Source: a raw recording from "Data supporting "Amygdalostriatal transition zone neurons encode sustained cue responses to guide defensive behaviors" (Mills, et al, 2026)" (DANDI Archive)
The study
The authors image calcium in Drd1a- or Drd2-expressing neurons of the amygdalostriatal transition zone (ASt), between the amygdala and the tail of the striatum, in freely moving mice during a reward-tone/shock-tone task, an unpaired control version, or contextual fear conditioning.

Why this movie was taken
It is one of many trials collected to compare cue-related activity across groups, not chosen for its content. Male Drd1a-Cre mouse K010 is an unpaired control: tones do not predict reward or shock. This is imaged trial 12 of 30, the counterpart of the shock tone. One-photon head-mounted Miniscope; the indicator (unnamed) brightens when a neuron is active. Left: fluorescence, mostly out-of-focus glow. Right: change from each pixel's baseline (30th percentile of the clip), smoothed, diffuse background subtracted; active cells are bright spots, paired light and dark edges residual motion. Motion-corrected by the authors; bleaching not corrected. 140 frames, 0 to 28.07 s, about 0.2 s each (3 raw frames averaged). Tone starts at 8.8 s, nominally 10 s long; shock or reward deliveries not logged; no port entry detected. Tracked body speed is highest around 21 to 22.4 s, also high around 23.8 to 26.6 s. Scale not recorded.

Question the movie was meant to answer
Does activity of individual Drd1a neurons change around an unpaired tone or with movement, and if so, in which cells, when and for how long?

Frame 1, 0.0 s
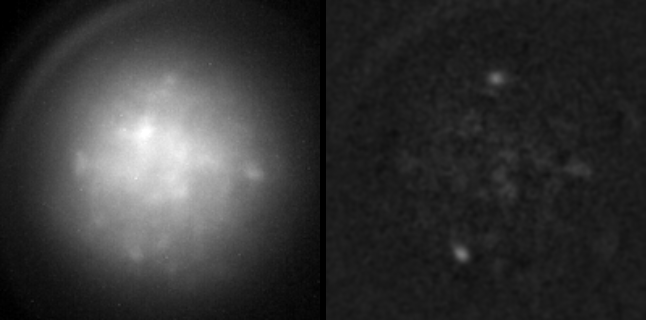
The Drd1a neurons of the ASt are probably mostly striatal-type GABAergic projection cells. Elsewhere in the striatum, such cells rest at a strongly hyperpolarised potential and fire only when a few powerful excitatory inputs drive them to threshold [PMC11057506]. Here those inputs are plausibly cortical, amygdalar and thalamic; auditory-related posterior intralaminar and peripeduncular thalamus projects strongly to this zone [PMC11082296]. D1 receptors, acting through Gs/olf and cAMP, then make that input more effective. Spiking opens voltage-gated calcium channels, and the indicator brightens as calcium enters, fading over about one to several seconds as calcium is cleared, so it probably reports bursts rather than single spikes, as argued for dorsal striatum [PMC9643681].

This trial asks whether a tone that predicts nothing for this mouse, or its own movement, recruits any of these cells.

Nearly nine seconds before the tone, the population is mostly quiet. Two well-separated cells, on opposite margins of the labelled field, stand clearly above their own baselines, so they were already active when the clip began and their onset is unseen. Weaker patches, in the middle of the field and at one flank, could be low activity, deeper cells or neuropil, or slightly higher fluorescence before bleaching. The broad glow in the raw image mixes many out-of-focus cells and processes and says little about any one. Sparse, tone-independent firing is therefore the starting state.

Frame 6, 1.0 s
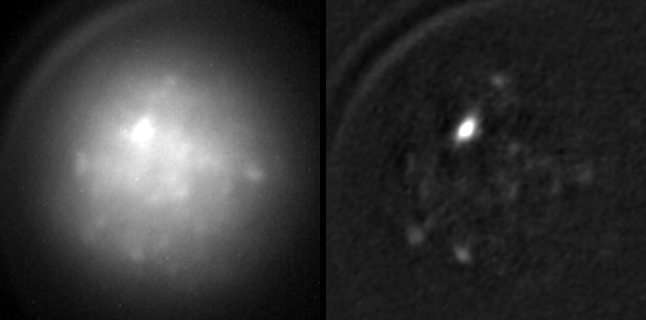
One Drd1a neuron has fired a strong burst, nearly eight seconds before the tone. It was indistinct from its surroundings at 0.4 s, emerged at 0.6 s and was still climbing at 1.0 s, by when it was also obvious in the raw fluorescence. A rise lasting several tenths of a second suggests a train of spikes, each adding calcium faster than pumps and buffers remove it, probably during a depolarised state driven by converging excitatory input. Its immediate neighbours do not join in, so the drive is selective for this cell or only this cell reached threshold.

The two cells active from the start persist, both dimming as their calcium falls. A weaker, blurred spot near the lower one appears by 1.0 s, a few tenths of a second after the main burst began. The field edge shifts slightly from 0.8 s, but far too little to create a spot this bright, so it is probably a second, deeper cell with a smaller transient. A small head movement might have accompanied these events, but the tone cannot explain them.

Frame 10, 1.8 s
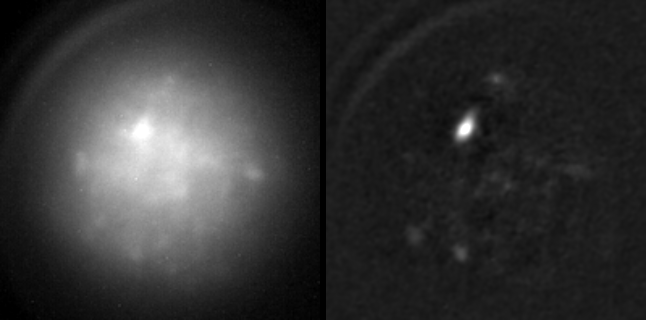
The bursting Drd1a neuron passes its peak and begins to clear calcium. Its signal is largest around 1.2 s, then the saturated core shrinks gradually to 1.8 s, though the cell remains by far the most active in the field. Spiking has probably slowed or stopped, letting pumps and exchangers outpace entry. The slow decline also reflects calcium unbinding from the indicator, so a few late spikes could be hidden within it. The clipped display conceals the true peak and early decay.

No immediate neighbour follows with a comparable burst, so this event shows no visible spread through the labelled population. A taper on one side of the cell becomes clearer by 1.6 s. It could be a proximal dendrite, an overlapping cell or a slight shift.

The weaker spot near the lower cell peaks around 1.2 s and fades from 1.4 s, the quick rise and slower fall of a calcium transient. Its brightness changes much more than the small field shift could produce, so a weakly active or deeper neuron explains it better than motion. The upper and lower cells persist weakly.

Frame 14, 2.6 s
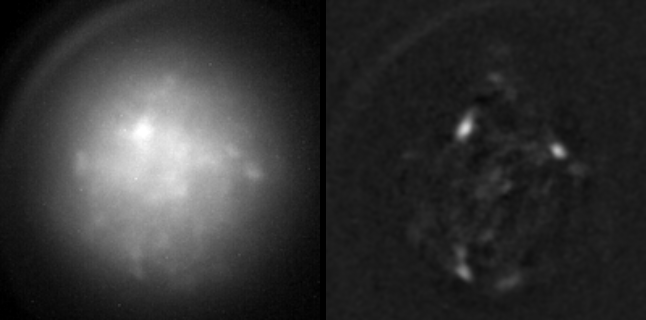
More Drd1a neurons become active while the first burst winds down, so the pre-tone population now fires in a staggered sequence. A cell on the flank, faint at 2.0 s, climbs quickly until 2.4 s and then levels off, also showing in the raw fluorescence. This looks like a short spike train. A second onset follows at 2.4 s beside the lower cell, farther toward the field margin, and is still rising at 2.6 s; the lower cell stays in place but dims, so this is probably a neighbour. A broader patch nearby could be a deeper cell or neuropil.

The first cell keeps clearing calcium and is no longer saturated in most of its core. Direct excitation by it is unlikely if these cells are GABAergic; separate or shared excitatory inputs reaching each cell at different times fit better. The field edge shifts again from 2.2 s, so movement might accompany the new activity and could exaggerate the fainter patches, but not the compact flank transient.

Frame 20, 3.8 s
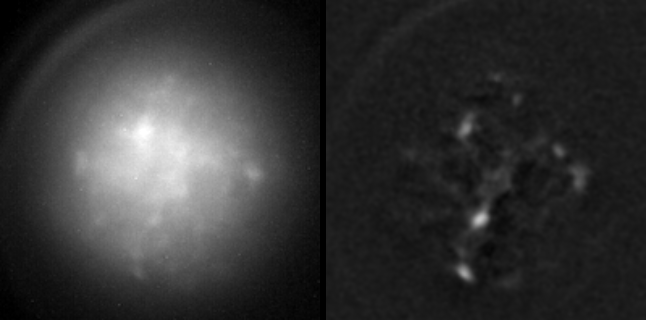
The pre-tone sequence of Drd1a neuron activity continues, passing to new cells as earlier ones clear calcium. The neuron near the lower field margin peaks around 3.0 to 3.2 s, then declines. Just outside the flank cell, a broader source rises from 2.8 s to about 3.2 s and only partly fades; its size suggests a slightly deeper cell or two overlapping ones. The newest recruit, between the field centre and the lower cells, is indistinct at 3.4 s, emerges at 3.6 s and is the strongest signal at 3.8 s, too abrupt and compact for drift. It probably has just begun a spike train.

The flank cell loses most of its signal in little over a second, whereas the first burster is still visible some 2.6 s after its peak. With the same indicator, that difference could mean occasional late spikes, or slower clearance after a larger calcium load. Dark patches beside the newest cell could reflect slight motion or background subtraction, so they are not evidence of inhibition.

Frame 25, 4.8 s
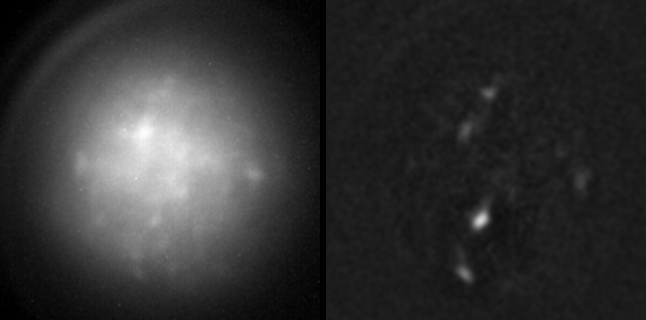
The most recently recruited Drd1a neuron, between the field centre and the lower cells, finishes its spike train and begins to clear calcium. It climbs to a maximum around 4.2 s, about 0.6 s after emerging, then dims slowly but is still the strongest source at 4.8 s. A short taper toward the field centre persists with it as the displaced field edge settles, so a calcium-filled proximal dendrite or an overlapping cell now fits better than a shift. The diffuse central patch and the dark patches fade together with that edge, suggesting they were largely motion or background.

Elsewhere calcium falls: the first burster and the lower-margin neuron weaken gradually, and the flank cell is almost back to baseline. At 4.8 s a compact source appears above the first burster, absent at 4.6 s, with little edge shift to explain it. It is probably another burst starting, still four seconds before the tone, which makes the staggered firing look spontaneous or internally driven rather than cued.

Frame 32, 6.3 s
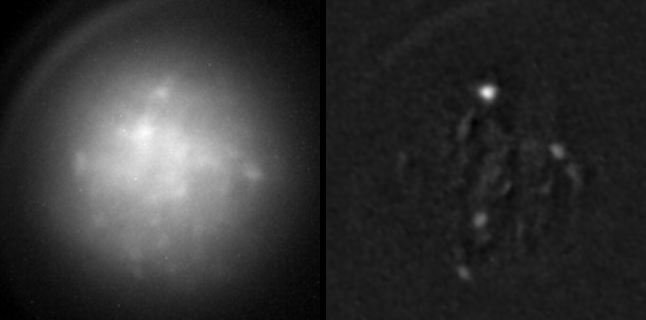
The Drd1a neuron above the first burster turns its 4.8 s onset into a full burst, still well before the tone. It climbs steeply through 5.0 s, clips the display by 5.3 s and shows in the raw fluorescence, so the field-edge shift that accompanies the rise cannot explain it. Spiking probably slows after that, because its core shrinks gradually from 5.7 to 6.3 s. A faint streak leading away from it could be a proximal dendrite, but it is strongest during that shift.

The cell between the field centre and the lower cells keeps clearing calcium. Its taper disappears before its body does, as expected of a thin dendrite, though an overlapping cell or motion remains possible.

By 6.3 s a compact source brightens where the flank cell had almost returned to baseline, so that neuron has probably begun firing again, about four seconds after its first transient. The streaky texture in the centre and outer flank looks like renewed motion rather than recruitment.

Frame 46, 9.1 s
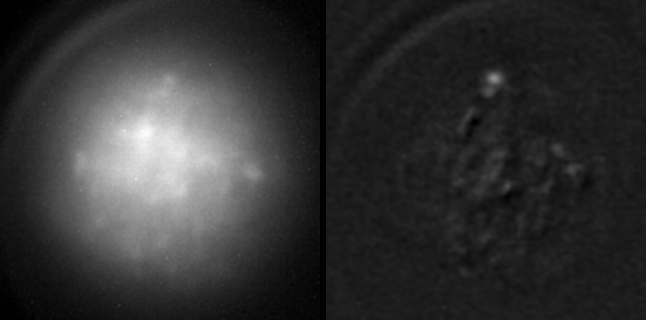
The Drd1a population reaches the tone on falling calcium, after two more bursts that began before it. The flank neuron's renewed firing becomes a full burst, strong by 6.7 s, then decays to about a quarter of its peak by 8.7 s, so the same cell bursts twice about four seconds apart. Just outside the upper burster, a neighbour emerges by 7.1 s and outshines it from about 7.5 s while the older cell keeps dimming; two distinct bodies point to a second neuron rather than drift. The neighbour lies where the upper cell was already active when the clip began, so it too is probably firing for a second time.

A thin curved process runs from this pair toward the flank cell, clearest around 7.3 to 7.9 s and fading before the newer cell's body. It is probably a calcium-filled neurite, but its owner is unclear, a vessel edge is possible, and it does not show a synaptic connection.

The lower cells approach baseline. At 9.1 s, about 0.3 s into the tone, no new cell has responded; the field edge shifts more, perhaps with a head movement. A slower response remains possible.

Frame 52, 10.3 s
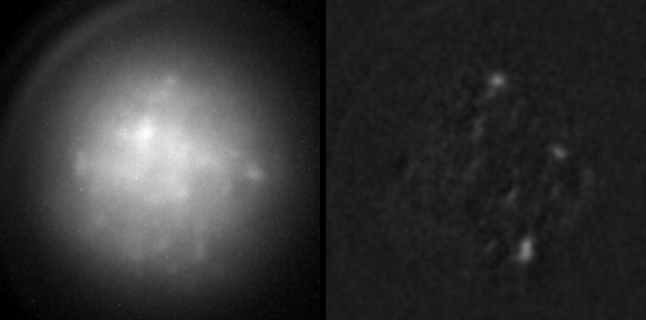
Two Drd1a neurons become active during the early tone, one after the other rather than as a synchronous response. The inner flank source, probably the same cell that burst twice before the tone, is already faint at 9.1 s, strengthens from about 9.5 s, peaks near 9.9 to 10.1 s and starts to dim by 10.3 s. The displaced texture around it disappears over the same period, so its rise reflects calcium entry rather than motion. A lower cell, absent at 9.9 s, emerges at 10.1 s and is the strongest source at 10.3 s, also showing in the raw fluorescence; it has probably just begun a spike train. Its elongated shape could include a proximal dendrite or an overlapping cell.

The lower onset comes about 1.3 s after the tone began, late for a direct auditory drive. It does fall within 9.8 to 11.2 s, when the mouse's mean speed rises to its highest so far, so movement-related input to this cell is a candidate, though the speed record is too coarse to show which came first. With roughly one onset per second before the tone, neither event needs the tone or the movement to explain it, although a slow or weak influence cannot be excluded from one trial. The upper pair continues to clear calcium slowly.

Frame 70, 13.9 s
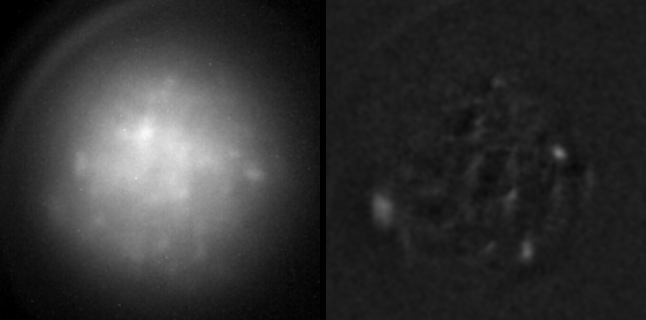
The lower Drd1a neuron completes one burst during the tone, then the population falls almost silent until two distant cells become active about five seconds into the tone. The lower cell is brightest around 10.9 to 11.1 s and dims gradually to 13.9 s, keeping its elongated shape. It takes about two seconds to lose half its signal, which suggests a large load or occasional late spikes. The flank neuron fades by 11.5 s, and the upper pair's residual signal nearly disappears. Only a weak, brief transient breaks the quiet, near 11.9 s in a cell between the centre and the lower margin. By 13.3 s the lower cell is the only strong source.

By 13.9 s the flank neuron is bright again, its fourth transient. Recurrence every three to four seconds or so, before and during the tone, points to ongoing or internally driven input rather than the cue. A broad source on the opposite margin, at most a faint haze at 13.3 s, is now strong; its blurred outline suggests a deeper cell or overlapping cells. Displaced texture returns with them, so a small movement might share their timing, but the texture does not explain either source.

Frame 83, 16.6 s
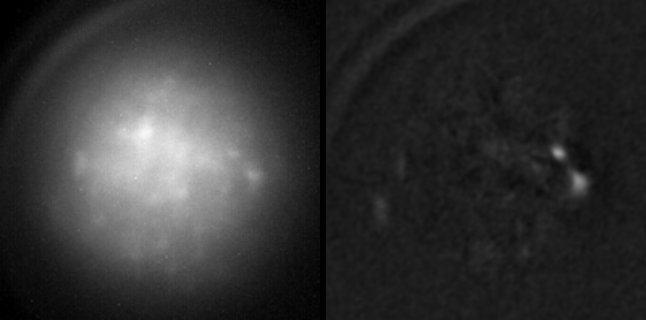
Two neighbouring Drd1a neurons on the flank become active almost together about seven seconds into the tone, after the population had nearly fallen silent. The inner flank neuron's fourth transient is brief, mostly gone by 14.7 s, so it probably involved few spikes. This cell and the source just outside it are indistinct at 15.8 s, rise by 16.2 s and are still strengthening at 16.6 s, when both also show in the raw fluorescence. The outer source is probably the one that followed the inner cell near 3 s. It stayed dark during the inner cell's other three bursts, so scattered light from the inner cell cannot account for it; the pair may share some excitatory input, but only on some occasions. The field edge shifts as they rise, suggesting a small movement; two compact bodies brightening in place fit calcium entry better.

Elsewhere calcium is cleared: the lower cell nearly vanishes by 15.8 s, and the opposite-margin source dims slowly. The late, local timing resembles the flank's pre-tone recurrence more than a response to tone onset.

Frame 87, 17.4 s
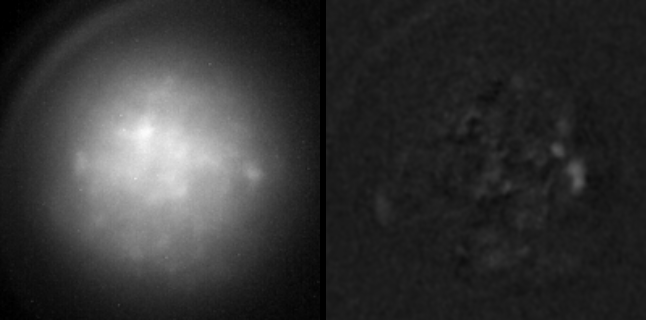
The flank pair of Drd1a neurons stops its joint burst almost as soon as it began. Both sources are brightest around 16.6 s and dim side by side, and by 17.4 s the inner cell has lost about half of its signal, so spiking probably slowed in both and calcium is being cleared. The matching rise is consistent with a brief shared excitatory input.

The outer source changes shape as it fades: its own peak dims while the part nearer the inner cell slowly brightens, leaving two lobes by 17.4 s. Opposite changes in adjacent lobes favour two overlapping cells over a single deeper one, with the second only now beginning to fire; drift could contribute a little. A faint, blurred source on the inner cell's other side emerges at 16.8 s and is fading by 17.4 s. It is brighter than the small shift can explain, so it is probably a weakly active or deeper neighbour.

The mottled texture in the centre looks like motion, not recruitment, with the tone still nominally on.

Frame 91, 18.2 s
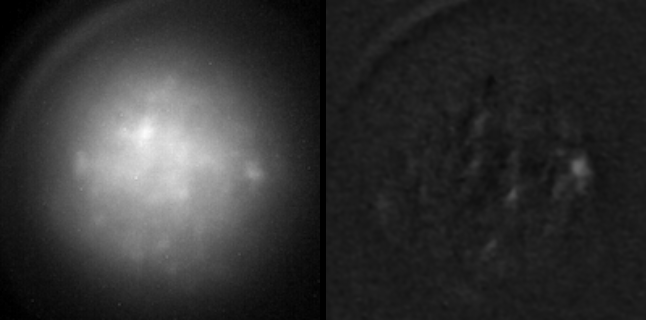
A separate Drd1a neuron overlapping the outer flank source fires its own burst while its neighbours clear calcium. The lobe nearer the inner cell brightens sharply by 17.6 s and peaks around 17.8 to 18.0 s, while the other lobe and the inner cell keep fading, the inner cell to a trace by 18.0 s. A soma and its own dendrite would be expected to brighten together, and this lobe was dark when the outer source burst at 16.2 to 16.6 s, so two cells are the better reading. The rise also outlasts the central mottling, which nearly disappears at 18.0 s, so motion does not explain it.

The flank therefore recruits its cells in turn: a pair near 16.2 s, then this neighbour about a second later. It may have received later input of its own, or a slowly building shared drive may have brought it to threshold last. It dims by 18.2 s, and although the field edge shifts then too, the loss is larger than that shift would cause, so the burst was short. The parallel central streaks arriving with that shift are probably motion. Nine seconds into the tone, new activity remains confined to the flank.

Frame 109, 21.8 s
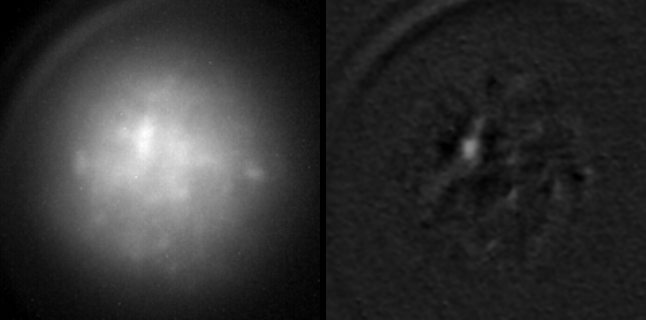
The Drd1a population falls nearly silent as the tone nominally ends, then one neuron near the field centre becomes active during the mouse's fastest movement. The outer flank lobe clears its calcium by 20.0 s. Meanwhile a compact cell between the centre and the lower margin, where a weak transient occurred near 11.9 s, is faint at 18.8 s, brightest around 19.0 to 19.2 s and nearly gone by 20.6 s, probably a short spike train. Its onset close to tone end could be chance. A blurred patch at the lower margin brightens and fades with it, probably a deeper cell.

At 20.6 s almost nothing is active. The central source is absent at 21.2 s but strong at 21.8 s, also extending the brightest area in the raw fluorescence, so a burst has begun. The field edge shifts too, but far too little to produce this rise. A streak leading from the cell toward the lower flank lights up at the same moment, so it is probably a calcium-filled dendrite, though an overlapping neighbour's process is possible. Movement-related input would fit this timing, but most cells stay quiet, and similar bursts occurred before the tone.

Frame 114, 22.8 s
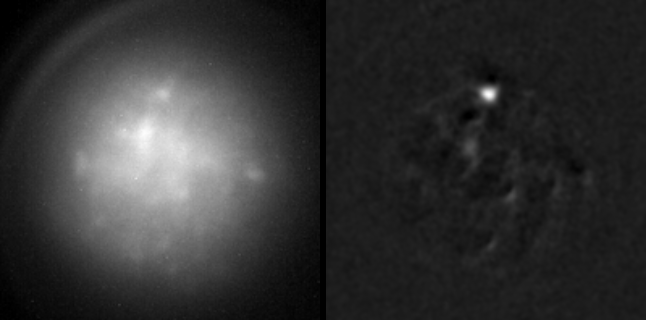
A Drd1a neuron near the upper margin of the labelled field fires a steep burst just as the mouse's fastest movement ends. It is absent at 22.4 s, compact at 22.6 s and the strongest source by 22.8 s, when it also shows in the raw fluorescence. This rise reflects calcium entry from rapid spiking rather than displacement. It sits exactly where the upper cell burst at 4.8 s, so it is very probably that neuron firing again some 18 s later. Input linked to slowing or stopping could drive it, but spontaneous recurrence fits equally well.

The central neuron is brightest around 21.8 to 22.0 s, then dims steadily, losing half its signal in about 0.8 s. Its rise took only about 0.2 s, so its spike train was brief. The decline remains when the small shift is allowed for, so calcium clearance rather than settling motion explains it. The streak toward the lower flank is gone by 22.4 s, before the cell body, as expected of a thin dendrite that clears calcium faster than the soma.

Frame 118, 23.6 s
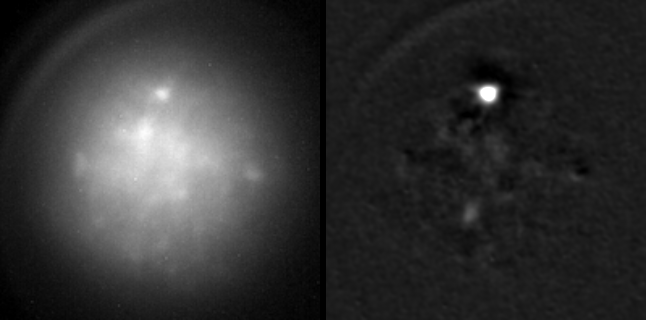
The upper-margin Drd1a neuron keeps firing through the gap between the mouse's two fast movements, adding to the burst that began at 22.6 s. It clips the change display by 23.0 s, but its raw fluorescence goes on rising to 23.6 s, reaching about one and a half times the peak of this cell's burst near 5.3 s. A rise lasting about a second implies a longer or denser spike train than before, with calcium entering faster than it is cleared almost to 23.6 s. The dark halo beside it grows with the field-edge shift and background subtraction, so it does not show that neighbours are inhibited.

The central neuron clears most of its calcium by 23.2 s. As it fades, a weaker source between the centre and the lower margin emerges at 23.2 s and strengthens to 23.6 s, starting a modest spike train; by position it is the cell that fired as the tone ended, near 19 s. Both onsets precede the second fast period, so that movement's measured speed cannot have triggered them, though preparatory input could. The diffuse central patches are probably motion or neuropil.

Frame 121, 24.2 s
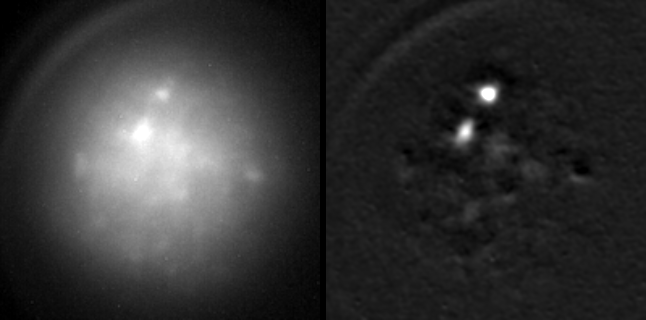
The Drd1a neuron that fired the first burst of the clip, between the upper-margin cell and the field centre, bursts again as the mouse's second fast period begins. Only a faint patch at 23.8 s, it becomes an elongated source at 24.0 s and brightens steeply by 24.2 s, when it also clearly brightens in the raw fluorescence, so rapid spiking and calcium entry explain it better than drift. Its position and elongated outline match the burst that began at 0.6 s, and the recurring shape fits a soma with a proximal dendrite, though overlapping cells remain possible. Movement-related input fits the timing now, but the same cell burst before the tone when the mouse was moving slowly, and nearby cells do not join in with comparable strength.

The upper-margin neuron has probably slowed its firing, because its saturated core shrinks after 23.6 s and its raw signal dims. The lower source fades over the same interval, consistent with only a short spike train. Weak central patches and the paired light and dark edge on the flank are probably mostly motion or neuropil.

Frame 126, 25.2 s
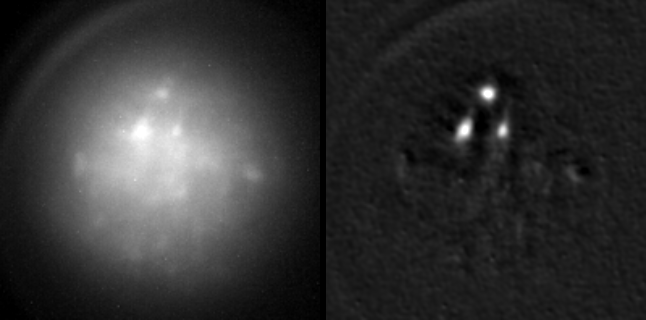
A third Drd1a neuron in the upper part of the labelled field begins firing about a second into the mouse's second fast period, while the two active cells beside it pass their peaks. The new cell is indistinct at 24.6 s, emerges at 24.8 s and is still climbing at 25.2 s. It also becomes a distinct point in the raw fluorescence, so a spike train probably drives calcium entry. Thin tapers appear in parallel on this cell and the elongated one, with other streaks, which suggests motion more than dendrites.

The elongated neuron is largest around 24.4 to 24.6 s, then shrinks slightly as its spiking probably slows. The upper-margin cell keeps clearing calcium gradually, and the lower source is lost by 24.8 s.

The three onsets are spread over about two seconds, so one synchronous movement signal does not explain them. Sustained movement-related input could bring cells to threshold at different times, but a similar onset rate occurred before the tone.

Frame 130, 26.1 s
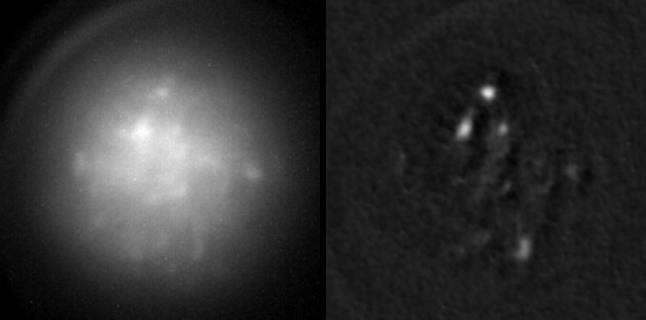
Activity in the Drd1a population moves to a cell near the lower margin late in the second fast period, while the three upper neurons all clear calcium. The lower cell is barely distinguishable at 25.4 s, emerges at 25.6 s and strengthens to 26.1 s, when it also shows weakly in the raw fluorescence. By position and elongated shape it is the lower cell that burst at 10.1 s, early in the tone, now firing at less than half that strength. Both of its bursts fall in periods of faster movement, which makes it a candidate for movement-related input, though two events in one trial could easily coincide by chance. It rises as the field edge settles, so calcium entry during a modest spike train is more likely than motion. A fainter haze beside it could be neuropil.

The third upper neuron loses about half of its signal within a second, so its burst was brief. The elongated and upper-margin cells dim more slowly, perhaps from larger calcium loads or late spikes. The elongated cell's taper outlasts the edge shift, which favours a dendrite.

Movement continues while these cells decay, so it does not by itself keep them firing.

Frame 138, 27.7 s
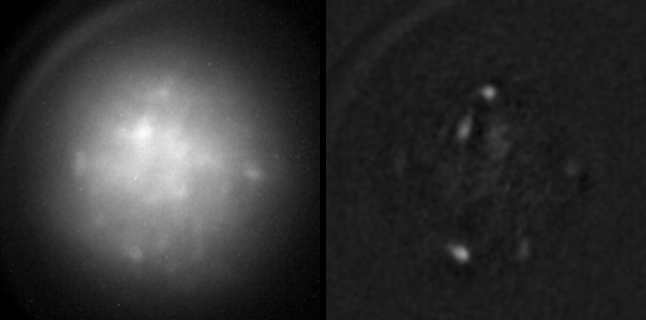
Another Drd1a neuron near the lower margin fires a short burst as the mouse's second fast period ends, while every other active cell clears calcium. The cell is only a faint patch at 26.3 s, is strongest by 26.7 s, when it also stands out in the raw fluorescence, and then dims steadily to 27.7 s. It lies exactly where the lower cell was already active when the clip began, so it is very probably that neuron firing again. Its spike train probably lasted only a few tenths of a second. A short taper stays with it while the central streaks come and go, so a proximal dendrite is plausible. Input linked to slowing could contribute, but the onset precedes the end of the fast period.

The neighbouring lower cell fades nearly to background and the third upper neuron's compact body is lost, leaving a haze that could be neuropil or deeper cells. The other two upper neurons decay slowly.

Throughout this trial, cells burst sparsely and mostly asynchronously, and more than half of the visible sources fire more than once. Onsets come at about one per second before, during and after the tone, and no more often during fast movement. No tone-locked or movement-locked recruitment is evident, although one trial cannot exclude a weak influence.

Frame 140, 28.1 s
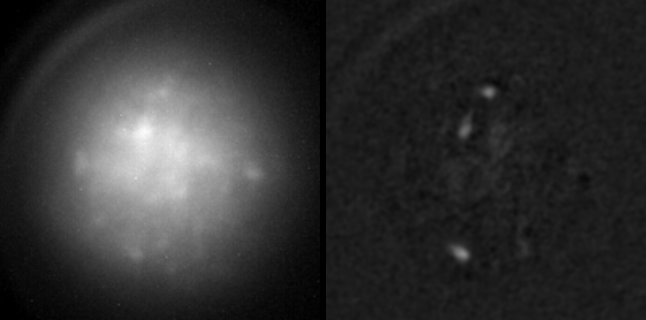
No Drd1a neuron starts a new burst as the recording ends; the population is just clearing calcium from earlier ones. The most recent lower burster dims only slightly and remains the brightest source, while the upper-margin and elongated neurons weaken beside it. The elongated cell keeps its short taper, consistent with a proximal dendrite. The weaker lower neighbour, a faint flank source and the haze beside the upper cells sink further toward background, so none shows renewed firing.

The upper-margin cell is still above baseline about 4.5 s after its peak, having taken nearly two seconds to lose half its signal. Such tails probably combine slow indicator kinetics, a large calcium load and perhaps late spikes. These tails outlast the fast movement, so lingering brightness does not measure how long a cell fired. Onsets are the better guide to any link with tone or movement.

